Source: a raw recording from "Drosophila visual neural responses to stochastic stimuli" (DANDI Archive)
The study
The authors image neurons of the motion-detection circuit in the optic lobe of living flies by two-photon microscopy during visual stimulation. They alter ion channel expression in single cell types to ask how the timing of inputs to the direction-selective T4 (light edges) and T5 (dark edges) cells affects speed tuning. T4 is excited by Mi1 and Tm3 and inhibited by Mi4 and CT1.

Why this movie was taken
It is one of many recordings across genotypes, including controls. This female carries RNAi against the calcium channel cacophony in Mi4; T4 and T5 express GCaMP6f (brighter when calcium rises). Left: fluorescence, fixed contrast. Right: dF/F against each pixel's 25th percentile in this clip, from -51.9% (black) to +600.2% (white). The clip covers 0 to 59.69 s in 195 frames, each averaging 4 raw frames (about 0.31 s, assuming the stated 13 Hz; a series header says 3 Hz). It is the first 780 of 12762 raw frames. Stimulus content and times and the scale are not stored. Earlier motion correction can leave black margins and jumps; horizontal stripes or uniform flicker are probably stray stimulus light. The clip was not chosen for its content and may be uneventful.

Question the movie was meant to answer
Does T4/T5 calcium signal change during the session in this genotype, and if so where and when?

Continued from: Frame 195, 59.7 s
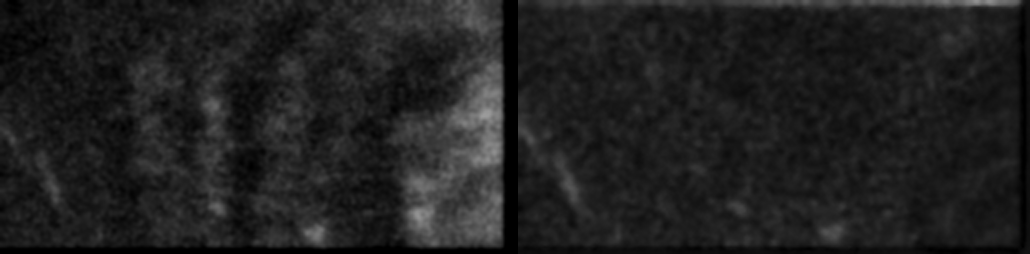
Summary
T4 and T5 compare inputs from neighbouring points in space, so motion in a preferred direction raises calcium. Each subtype sends axons to one lobula plate layer, where neighbouring terminals represent neighbouring parts of visual space. GCaMP6f here shows presumed terminals at rest, punctuated by four strong episodes.

The first (about 11.4–14.2 s) and second (about 24–26 s) were led by the outermost layer, with weaker middle-band activity and little in the layer between. The third (about 33–36 s) and fourth (about 45–48 s) were led by that formerly quiet layer and ran the opposite way. Terminals lit in turn while holding position, crossing the view in about 2.5–3 s, as expected if a moving feature crossed the eye.

Light over the whole field also changed. It rose from about 8 s, fell from about 21 s, rose from 32 s, fell from about 48 s and rose again from 56 s. The rise was nearly equal in dim and bright tissue, so it is probably stray light from the display. The episodes fit a bright edge and then a dark edge sweeping one way, followed by the same pair sweeping back. T4 would then lead episodes 1 and 3, and T5 episodes 2 and 4.

Each visible wave fell to or near baseline within seconds, probably through drive ending, calcium clearance and indicator decay. Fine processes, probably T4 and T5 cell-body fibres, lit around the episodes.

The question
The movie answers this largely for where and when. T4/T5 calcium clearly changes, reaching the +600% display ceiling in single boutons or small clusters. The frame at 13.5 s shows outermost-layer and middle-band activity; 33.2 s shows the neighbouring layer leading. Sequences at 12.0–14.2, 24.3–25.8, 33.2–35.4 and 45.5–47.7 s show activity passing along layers, while 0.0 and 43.1 s show rest. Raw fluorescence rises too, so dF/F scaling did not create these events.

The timing is not particular to this genotype. Two other flies with the same knockdown and two Mi1-driver controls brighten and dim on nearly the same schedule, with calcium transients close to 12, 24–25 and 33–35 s, and mostly weaker ones near 46–47 s. The episodes are therefore almost certainly stimulus-locked. No knockdown effect can be read from this: the imaging planes differ, the controls carry another driver, and the stimulus is inferred from leaked light. Layer identities are also inferred, and GCaMP6f does not separate T4 from T5.

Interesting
1. The wave reverses when the leading layer changes. The onsets pair up, 12.3 s apart within each direction (11.7 and 24.0 s; 32.9 and 45.2 s). Fibres beyond the outermost layer suggest the cell-body side of the lobula plate, so these two layers are probably 4 (downward) and 3 (upward) [PMC5582866]. I am confident of the reversal, fairly confident of the layers. Aligned stimulus logs and layer markers would test it.

2. Within each direction, one wave goes with rising light and one with a bright field that then falls. If these are bright and dark edges, T4 and T5 each get their own episode, and a Mi4 defect should appear mainly in episodes 1 and 3. This is likely, but the fall in light is clear only as the fourth wave ends; another recording with stronger light leak dims slightly earlier, from about 46 s. T4-only and T5-only drivers would settle it.

3. During the third episode, weak patches in the outermost layer and in the band nearest the mass moved against the main wave (32.6–34.5 s). The movement is measurable, the cause unknown: a second moving feature, or columns at another depth. Volumetric imaging would separate these.

